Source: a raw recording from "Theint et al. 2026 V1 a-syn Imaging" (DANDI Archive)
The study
Lewy body dementias involve alpha-synuclein aggregates in cortical neurons and impaired visual perception. The authors inject primary visual cortex (V1) of Thy1-jRGECO1a mice with alpha-synuclein pre-formed fibrils, which seed aggregates, or a control solution, then image the awake mice through a cranial window over the following months.

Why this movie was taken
It is one of many recordings of spontaneous or grating-evoked activity. Here the head-fixed mouse faces a black screen, 2 months after injection, with no grating stimulus; the file does not say which injection it got. The view is the upper layers of V1. jRGECO1a brightens in neurons and their processes when they fire; it does not report aggregates. Left: fluorescence. Right: rise above each pixel's 30th percentile in this clip (black 0%, white +62%); faint flickering grain is photon noise. Pixels are 1.1 µm, so each panel is about 410 µm wide. The clip is a 60 s excerpt (raw frames 608-1207 of 3000, 10 Hz), averaged in fours to 0.4 s per frame, aligned and smoothed. Brief events are blurred; motion in depth and bleaching are uncorrected. The clip was not chosen for its content and may be uneventful.

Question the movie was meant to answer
What spontaneous activity occurs in this field of V1, where and when, without a visual stimulus?

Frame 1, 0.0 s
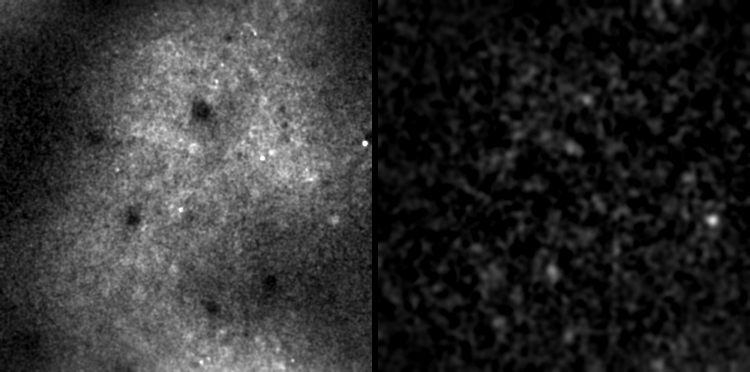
The excitatory network in upper V1 is mostly quiet as the clip opens, with one cell-sized site clearly active. In Thy1-jRGECO1a mice the sensor is carried mainly by pyramidal neurons [PMC6181368]. Spikes open voltage-gated calcium channels, and calcium binding brightens the sensor. In published lines of this mouse the signal then halves in about 110-180 ms [PMC6181368], so each 0.4 s frame sums a burst rather than resolving spikes, and a cell that stays bright for several frames is probably still firing. The diffuse glow is mostly neuropil, the mesh of dendrites and axons, with few cell bodies standing out. The round dark gaps are probably vessels crossing the plane, and the broad dim bands probably shadows of surface vessels.

The strongest rise is a compact spot about 10-13 µm across near the edge of the field, matching a soft round body in the fluorescence, so probably a soma. A few fainter rises, including one over a bright patch near the centre, may be weaker activity. The sharpest bright puncta show no matching rise. In V1, jRGECO1a is known to build up in lysosomes in a poorly responsive form [PMC4846379], so they are probably such deposits or autofluorescence, and cannot be read as alpha-synuclein aggregates.

With a black screen, firing should reflect ongoing cortical and behavioural state rather than grating drive. The test is whether cells fire singly or together; no synchronous neuropil rise is visible yet.

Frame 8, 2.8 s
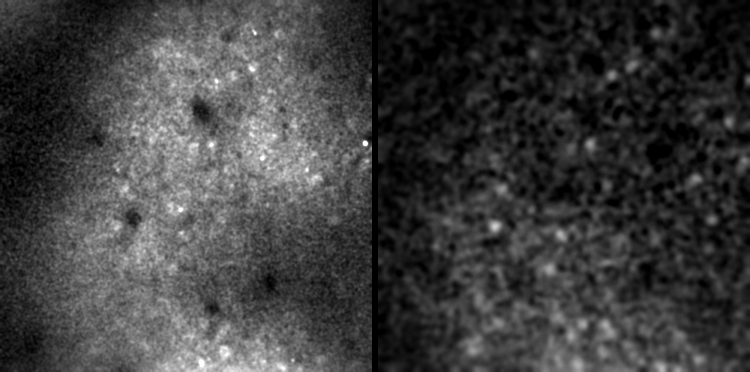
The network moves from isolated firing to a brief lull, then to more widespread activity. The cell active at the start fades within one frame as another, over the broad shadow, fires strongly at 0.4 s and is gone by 0.8 s, when almost the whole field is quiet. Such a short transient fits a small burst followed by calcium clearance. A few scattered sites flicker up at 1.2 s.

From 2.0 s a soma-sized site about 20 µm from a vessel brightens, dips at 2.4 s and recovers by 2.8 s, which suggests repeated firing. By 2.8 s several other small sites are up, some matching newly bright bodies in the fluorescence, and the neuropil has risen by about 10% across the lower half of the field while the upper half barely changes. That fits shared synaptic drive to part of the field, perhaps from arousal or movement, since neuropil pools calcium from many dendrites and axons. The upper vessel looks smeared, so the brain may have moved within this frame, but the fine puncta keep their brightness, which makes a shift in depth an unlikely source of so broad a rise. If the rise outlasts the smear, network activation becomes more likely still.

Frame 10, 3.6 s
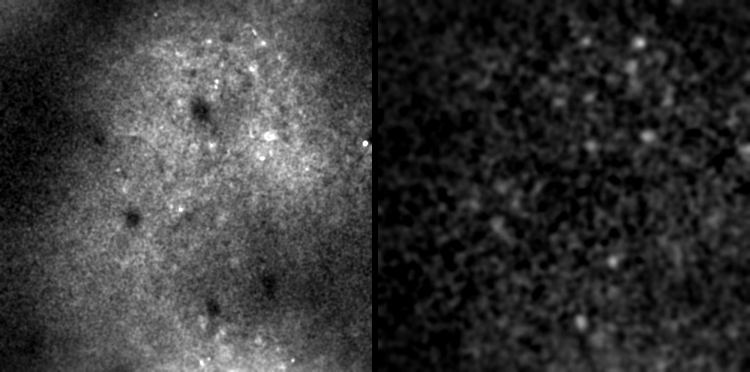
Activity in this part of V1 returns to separate cells, with one neuron dominating. At 3.2 s a soma-sized body about 20 µm from a vessel in the shadow brightens sharply in the fluorescence, off the display scale in the rise map, and by 3.6 s only a modest signal remains. The abrupt onset and quick fall suggest a short burst, followed by calcium clearance. The repeatedly active cell near the other vessel fades, so its firing has probably slowed or stopped.

The lower-field neuropil rise shrinks in steps, to about 5% at 3.2 s and 2-5% at 3.6 s. It outlasts the smear of the upper vessel, which meets my test and favours shared network drive over brain motion. A sensor that halves in under 0.2 s would have cleared a single brief input by now, so the drive probably waned over about a second.

By 3.6 s other compact sites rise in the upper field, including a body in the bright patch, probably a soma firing. Several fine puncta and a thin curved process also come into view there, so a small depth shift may produce some of these rises, and I would not call them a synchronous event.

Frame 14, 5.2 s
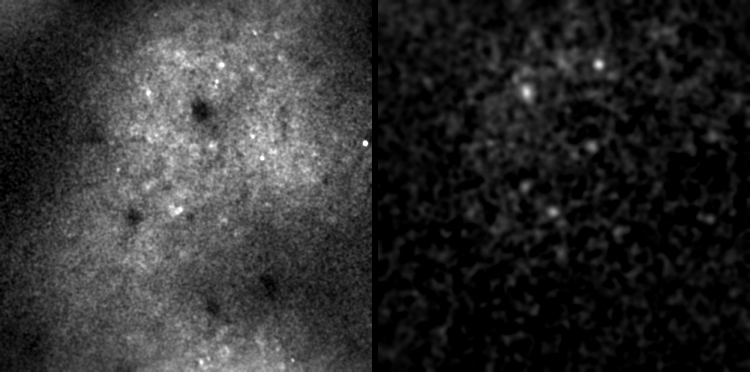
Firing passes from one small set of neurons to another, with no field-wide wave. A compact upper-field site, already faintly up at 3.6 s, strengthens to a bright peak at 4.4 s and drops sharply by 4.8 s, as expected if calcium builds up over several spikes and is then cleared. At 4.4 s the cell that opened the clip, near the field edge, fires again with a somewhat elongated profile, perhaps a soma plus part of a dendrite, and is gone by 5.2 s. It is the first clear repeat firer. A third site along the shadow edge is up only at 4.8 s.

By 5.2 s two new upper-field sites rise strongly, with matching bright bodies in the fluorescence, and weaker ones appear nearer the centre. Near-coincident firing from shared input is possible. However, one shadow vessel looks fainter, so a small depth shift may contribute to the weaker rises. The lower neuropil falls at the same time. The curved process seen at 3.6 s was gone by 4.0 s, which supports my earlier suspicion of such shifts.

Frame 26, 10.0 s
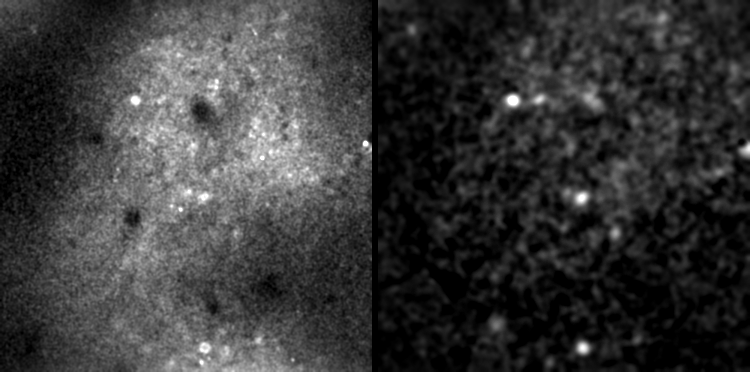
V1 fires in brief clusters separated by a lull. From 5.6 to 6.0 s two round bodies just under 40 µm apart in the upper field are strongly up, beyond the display scale, with weaker sites around them. Their shared onset and matched duration suggest common input, though cells drifting into the plane could contribute. By 6.8 s they have mostly faded. Only two modest sites near the second, smaller vessel stand out at 7.6 s, and at 8.4 s almost the whole field is at baseline.

Firing resumes at 9.2 s. A cell about 40 µm from the upper vessel, already weakly up at 5.2 and 6.0 s, rises again, so it is probably a repeat firer. So is one of the 5.2 s upper-field sites. By 10.0 s other neurons have taken over: a bright soma about 70 µm from the upper vessel, a body near the centre, and a cell at the bottom whose dim centre fits a sensor kept out of the nucleus.

The upper neuropil rises by about 4-7% with them. A bright edge punctum leaves a paired dark-bright signal, showing a sideways slip of about 1 µm. That cannot lift the smooth neuropil over half the field, and the fine puncta keep their brightness, so shared input to the upper field is the likelier cause.

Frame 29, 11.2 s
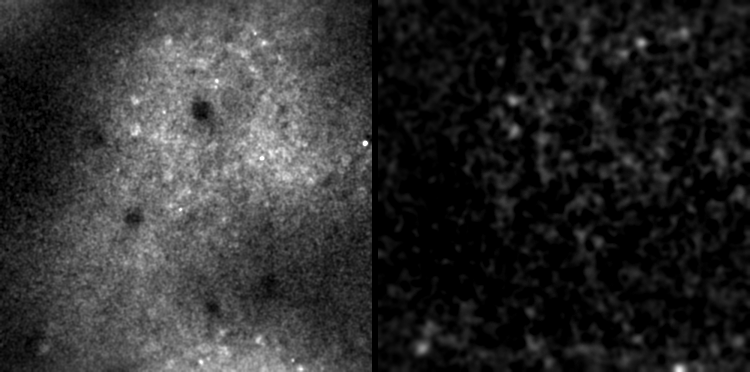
The cluster of firing winds down, each neuron on its own time course, while a second small set briefly joins. The bright soma about 70 µm from the upper vessel stays strongly up through 10.8 s, then falls to a weak signal by 11.2 s. With so fast a sensor, that plateau suggests repeated spikes sustaining calcium. The central cell falls to a weak signal by 10.4 s and rebounds to a moderate one at 10.8 s, closer to two brief bursts. The cell at the bottom with the dim centre is still intense at 10.4 s, fades by 10.8 s and is gone by 11.2 s. At 10.8 s three other sites appear, one at the top of the field, one toward its edge and one low down, and all are gone in the next frame. A weaker site low in the field outlasts them, slightly stronger at 11.2 s.

The staggered declines argue against one shared shutdown. A second body becomes visible about 35 µm from the fading soma, so a small depth shift may exaggerate that drop. The upper neuropil eases from its 10.0 s peak by 10.4 s and stays slightly raised at 10.8 s, consistent with brief shared input that outlived the first burst.

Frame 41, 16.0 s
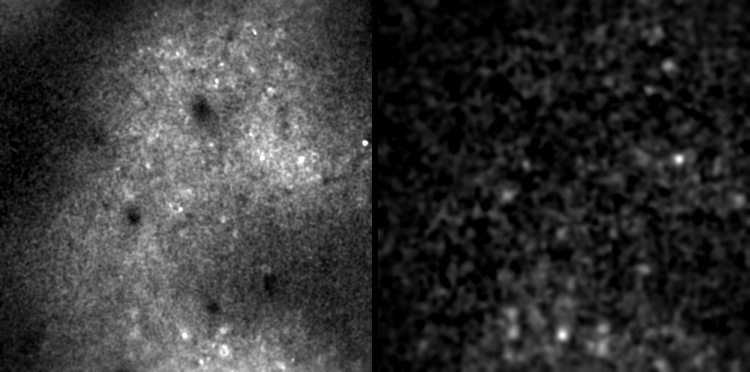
V1 again fires as a relay of mostly different neurons, broken by a field-wide low. A soma at the field edge, up since 11.6 s, is strongly active at 12.0 s and undetectable by 12.8 s, when an upper-field cell peaks. That cell has faded by 13.6 s, with two other somata and several weaker upper sites up, so the bursts are brief and partly overlapping.

In the bright patch, compact rises at 12.8, 13.6 and 16.0 s lie about 12-25 µm apart while the vessels hold position. They are therefore probably neighbouring cells taking turns, not one repeat firer.

At 14.4 s the neuropil drops by about 9% in every part of the field, no cell stands out, and by 14.8 s all of it is back. The fine puncta, which carry little calcium signal, do not dim. That argues against a depth shift or a loss of illumination and favours a brief withdrawal of shared synaptic drive, which this fast sensor can follow. From 15.2 s separate somata fire again, including the repeat firer about 40 µm from the upper vessel. By 16.0 s one lower-field soma is strongly up, and fainter bodies, one with a dim centre, rise with the lower neuropil, so local shared input is plausible.

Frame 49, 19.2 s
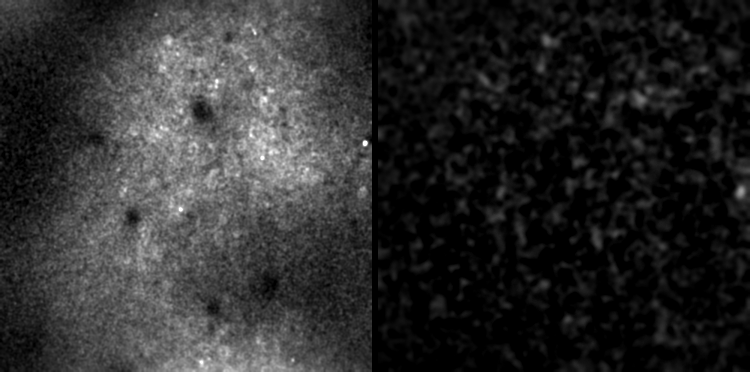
V1 gathers several neurons into one brief burst, hands firing on to others and then falls nearly silent. As the lower-field soma fades at 16.4 s, a central body fires strongly. At 16.8 s it is joined by a cell about 20 µm from the upper vessel and another about 45 µm from itself, all three bright enough to exceed the display scale, while neuropil is raised about 4% over the field. This near-coincidence fits shared excitatory drive. Two of the three are weak by 17.2 s, but the vessel-side cell stays intense, is still strong at 17.6 s and is gone by 18.0 s, so it probably kept firing longer.

Other cells last longer. Two neighbours at the bottom, about 17 µm apart, rise together at 17.6 s and stay up at 18.0 s, which could reflect shared input. One soma in the bright patch remains detectable from 17.2 to 18.8 s, so not every cell there fires briefly.

By 19.2 s only a soma at the field edge stands out clearly, the same one that fired at 12.0 s, and the lower neuropil is at baseline. The vessels are well defined and the fine puncta unchanged, so a real lull in shared drive is likely.

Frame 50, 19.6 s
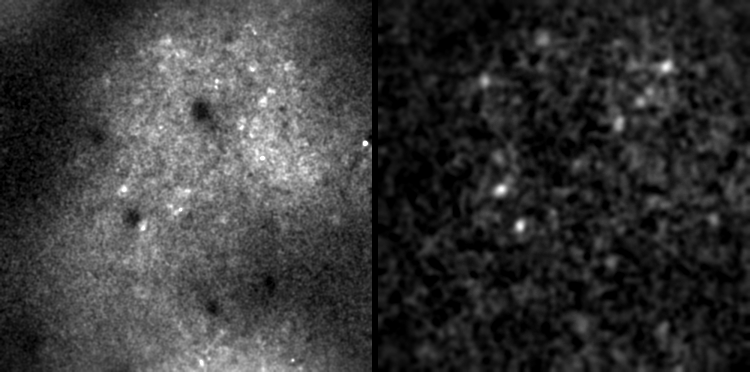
V1 leaves its lull within one frame, as several scattered neurons become active while the cell at the field edge falls silent. Two cells flanking the second vessel, about 45 µm apart, rise most strongly from near baseline; both had shown weaker rises around 7.6-8.0 s. Compact bright bodies appear at the same places in the fluorescence, so they are probably somata loading calcium during short bursts. A third strong site in the upper field is a member of the 6.0 s pair firing again, with weaker sites between it and the bright patch; one of these and another near the top were already faintly up at 19.2 s.

The neuropil rises by about 5-6% in every part of the field at the same time. A sparse set of somata on a field-wide neuropil rise fits returning shared excitatory drive that takes only some cells to threshold, although 0.4 s is too coarse to show whether those cells fired together.

The upper vessel has gained a smeared tail and extra puncta appear near the centre, so a small brain shift may have brought some weaker bodies into view. The established puncta hold their brightness, so it cannot easily explain the rise as a whole. If the two vessel-side cells fade separately while the vessels hold steady, real firing becomes more likely.

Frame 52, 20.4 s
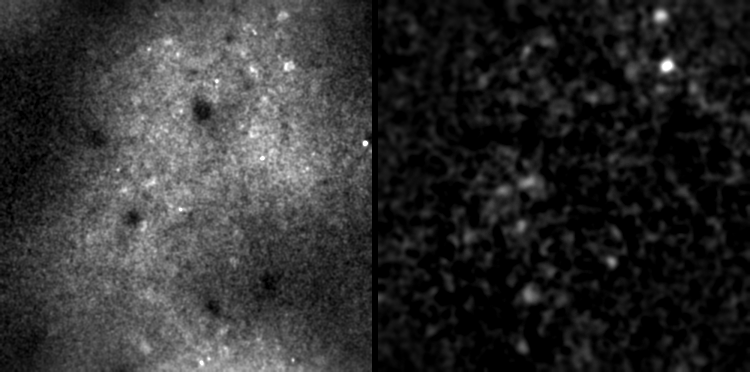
V1 passes its strongest firing from the pair of cells beside the second vessel to two neurons in the upper field. The vessel-side cells stay strongly up at 20.0 s, while neuropil remains raised about 4%, then both fall to weak signals by 20.4 s as the neuropil returns to its usual level. That matched time course fits shared input followed by calcium clearance, but it does not meet my test of separate fading, and a small shift in depth as the upper vessel rounds up could exaggerate the drop.

A soma at the top of the field fires abruptly at 20.0 s, exceeding the display scale, and is already declining by 20.4 s. Its neighbour, about 55 µm away, was already up and peaks at 20.4 s, probably as a second burst adds calcium. Their different timing suggests individual firing within an active patch.

The weaker sites near the bright patch are gone by 20.0 s, so somatic recruitment stays sparse even while the neuropil is raised. Faint rises lower in the field remain uncertain.

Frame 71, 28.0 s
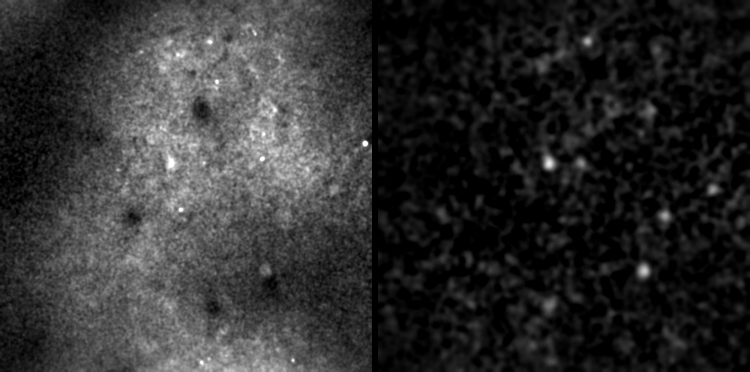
V1 first recruits a wider group, then runs down to a near-lull and starts again with scattered cells. At 20.8 s three somata 80-120 µm apart exceed the display scale, one of them the upper-field cell that peaked at 20.4 s, and about nine weaker sites are up, including its 6.0 s partner. Neuropil is no more than average, so this is firing of a cell group rather than a field-wide rise. The fine puncta dim about 10%, so motion may have added some weak sites.

Both upper-field neurons from 20.4 s are close to baseline by 21.6 s. One then fires repeatedly from 22.4 to 23.6 s, with a different neighbour about 40 µm away at 22.8 s. A changing partner argues against a fixed pair and fits loosely shared input. By 24.0 s almost everything is quiet. At 25.2 s the cell that opened the clip returns, and a weak lower-field site from 20.4 s is up until 25.6 s. At 26.8 s the neuropil lifts diffusely for one frame without strong somata.

By 28.0 s a central soma fires most strongly, with a weaker site about 35 µm away, another soma beside a shadow vessel and two sites nearer the field edge. Ring-shaped cell outlines emerge in the upper field with little matching rise. They probably show nucleus-excluded sensor coming into focus, so a small depth shift may add to this apparent recruitment.

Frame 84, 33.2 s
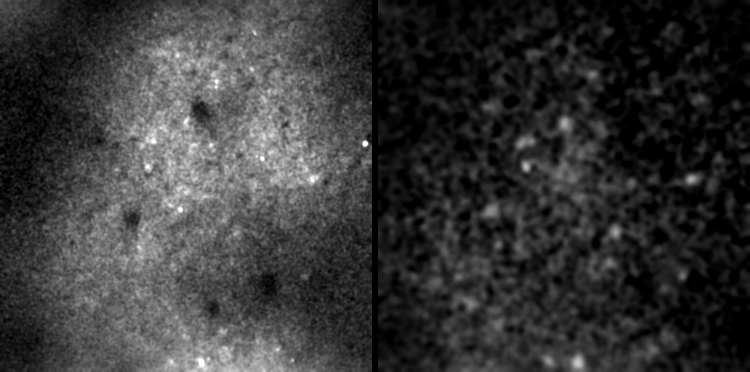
V1 twice falls almost silent as a whole, and between these lows passes firing through single neurons. At 28.4 s the neuropil drops about 7% in every part of the field and the central soma and its companions are gone; by 28.8 s it has largely recovered and one cell about 40 µm from that soma fires alone. The fine puncta do not dim at 28.4 s, so a brief loss of shared drive is more likely than a depth shift.

At 29.2 s a cell beside the second vessel fires beyond the display scale and is weak by 29.6 s, when the repeat firer about 40 µm from the upper vessel takes over. At 30.4 s a cell at the bottom lights up as a clear ring, as expected from calcium loading around a nucleus that excludes the sensor, and it fades by 31.6 s. These look like brief bursts in different cells, with little sign of shared recruitment.

At 32.4 s the upper neuropil sinks, and at 32.8 s the whole field is about 8% down with no active site. By 33.2 s neuropil has rebounded everywhere, most in the lower field at 6-9% above its usual level, with several modest sites. Shared drive withdrawn and then returned, perhaps with arousal, could do this. Here, though, the puncta are about 10% dimmer in both frames and the vessels trail tails, so brain motion may contribute.

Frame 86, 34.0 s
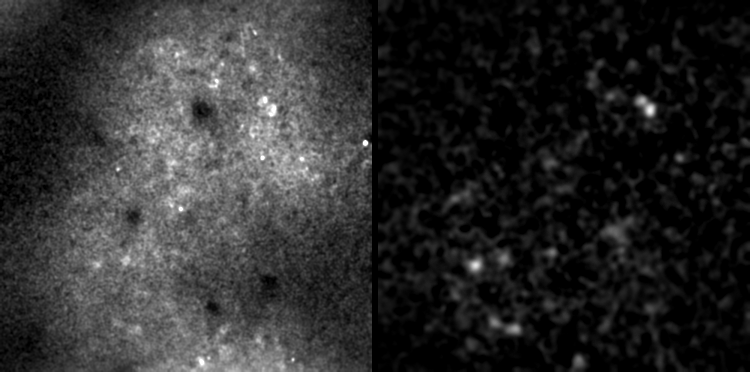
V1 turns the diffuse rise into sparse firing in distinct neurons, and several of them keep going after the neuropil falls. At 33.6 s two adjacent upper-field somata, about 13 µm apart, brighten together from near baseline. They remain strongly up at 34.0 s, one with a dim centre as expected of nucleus-excluded sensor. A cell below the second vessel and one near the bottom also stay up, each joined by a weaker neighbour 20-30 µm away, so local shared input is plausible.

Other neurons fire more briefly. A cell at the shadow edge, already weakly up at 33.2 s, peaks at 33.6 s and leaves only a faint diffuse signal, while the repeat firer near the top is gone within a frame.

The neuropil is still 6-9% up in the lower field at 33.6 s, although the fine puncta have regained their full brightness. The rise therefore outlasts the earlier sign of motion, which favours real shared drive. It falls to its usual level by 34.0 s as the upper vessel rounds up. The somata that persist beyond it are the most convincing sustained firing, probably driven by repeated spikes rather than the background rise.

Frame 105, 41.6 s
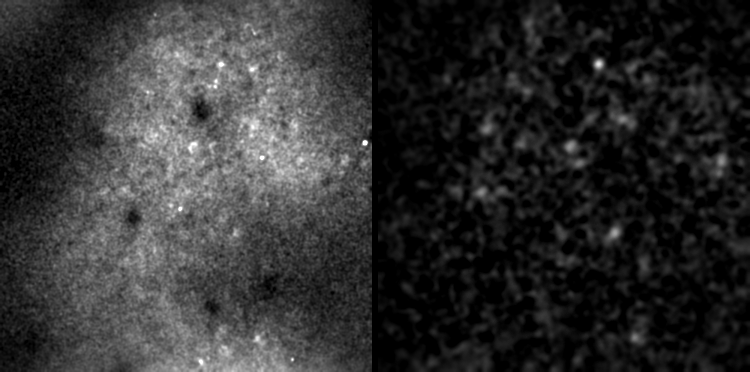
V1 lets the previous group fall silent, recruits two further small groups, drops into a field-wide low, and then recruits scattered cells again. By 35.2 s the paired upper-field somata and the lower-field cells are at baseline, as expected once firing stops and calcium is cleared. Only one top soma is then strongly up. By 36.4 s it has given way to a small cluster about 30 µm away, which fades by 37.6 s.

Meanwhile at 37.2 s a soma in the bright patch fires beyond the display scale with several bodies in the middle of the field, and almost all are gone a frame later. At 38.4 s the repeat firer about 40 µm from the upper vessel becomes intense. It is still up at 38.8 s, when the upper-field cell last seen at 23.6 s and a body beside the second vessel join, as neuropil rises about 3%. This looks like brief group recruitment by shared input. At 39.2 s a central soma and two bodies below the upper vessel are up with the lower neuropil.

By 40.4 s these are gone, and neuropil is 5-7% down everywhere, with the upper field still low at 40.8 s. The fine puncta hold steady, so a withdrawal of shared drive is more likely than a depth shift.

By 41.6 s one member of the top cluster and one body below the upper vessel return, probably as repeat firers. The active central cell now lies about 20 µm from the earlier one, so it is probably a neighbour.

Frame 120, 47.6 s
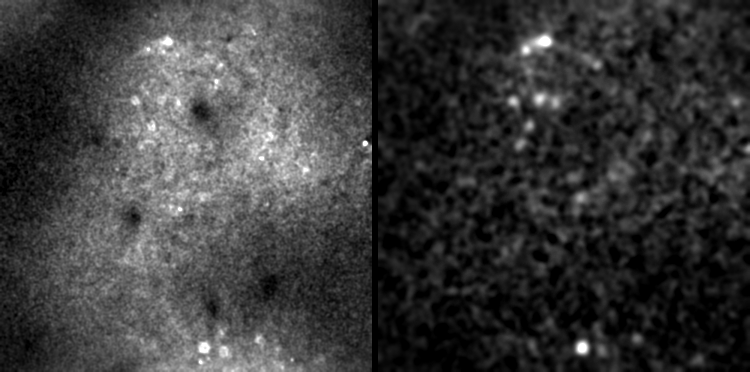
V1 sinks into a prolonged lull and then recruits many neurons together. The body below the upper vessel is only weakly up at 42.4 s, one site beside the second vessel is up at 43.6 s, and a diffuse rise at 44.8 s has gone by 45.6 s. At 46.4 s only a soma at the field edge and an upper-field site stand out, at 46.8 s the whole field is low, and at 47.2 s the repeat-firing top site is almost alone.

At 47.6 s neuropil rises everywhere, by about 10% in the upper field and 4-5% in the lower, with about a dozen sites active. A soma about 15 µm from the 46.4 s site exceeds the display scale, and a thin curved process runs about 60 µm from it. This could be one neuron, with spikes propagating back into a dendrite and loading it with calcium. It ends near the top site, which fired a frame earlier and is already fading, so the process may belong to either.

Several bodies rise 30-70 µm from the upper vessel, suggesting shared local input, while a bottom soma fires strongly; its neighbour about 20 µm away was up at 44.8 s, so the two are not locked together. Suddenly sharp outlines suggest a small depth shift that may add some weak sites, but the fine puncta stay equally bright, so it hardly accounts for the broad rise.

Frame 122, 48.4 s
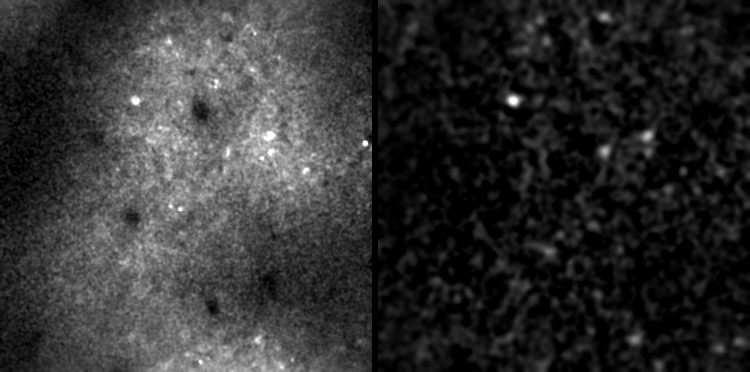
V1 keeps its broad recruitment for one more frame, then narrows to a few sustained cells. At 48.0 s about fifteen sites are active, as many as at 47.6 s, and neuropil is still raised 4-7% over the whole field; by 48.4 s about six sites remain and neuropil has partly fallen. In the group beside the upper vessel, one soma strengthens at 48.0 s and stays strongly up at 48.4 s, while neighbours about 30-50 µm away weaken and are near baseline by 48.4 s. Shared input could have started them together, but that soma probably kept spiking.

The top soma is still strong at 48.0 s and gone by 48.4 s. Its curved process disappears first, consistent with faster calcium clearance in a thin dendrite, or with the process leaving the plane.

A soma in the bright patch turns on at 48.0 s and persists, joined at 48.4 s by another about 50 µm away, so recruitment is staggered.

The bottom soma fades at 48.0 s and is silent by 48.4 s. The ring outlines of both it and its little-active neighbour soften with it, so a small depth shift may have exaggerated some of these rises. A rise that lasts from 47.6 to 48.0 s while the fine puncta stay bright is nevertheless best read as real shared recruitment.

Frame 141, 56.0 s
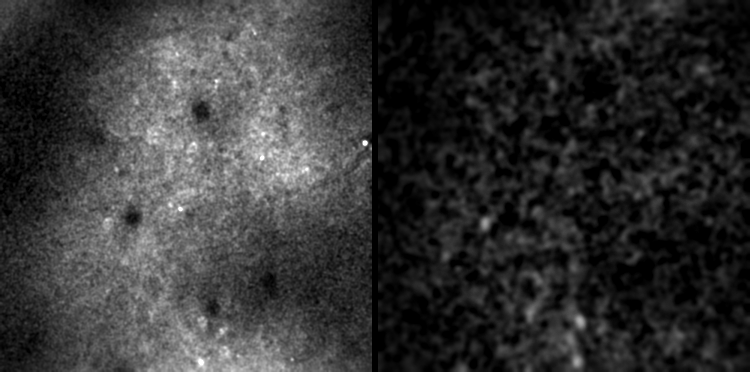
V1 recruits scattered neurons in overlapping bursts, empties into its longest field-wide low so far, then recovers diffusely. At 49.2 s the sustained soma near the upper vessel is joined by two others beyond the display scale, in the bright patch and near the bottom. The sustained soma leaves only a faint elongated signal by 50.8 s, so its firing has probably stopped. A soma nearer the field edge exceeds the scale at 49.6 s and then fades, whereas a top cell is up at 49.6 and 50.8 s. A central site rises at 49.6 and 52.0 s but not 50.8 s, making it a probable repeat firer. At 51.6 s two somata about 30 µm apart in and near the bright patch fire strongly together.

From 52.4 to 53.6 s somata and neuropil are almost all at or below baseline. The vessels are crisp and the fine puncta are no dimmer, so a withdrawal of shared synaptic drive is likely. Signal has slipped about 5% over the clip, probably by bleaching, which deepens this low somewhat.

At 54.4 s the top soma and the top site that flanked the 47.6 s process fire together, though no process is visible between them. The soma alone dominates at 54.8 s, and a lower-field cell follows at 55.2 s. By 56.0 s the neuropil has lifted broadly, with modest rises near the second and shadow vessels. Returning shared input could explain this, but the puncta are about 10% dimmer, so motion may contribute.

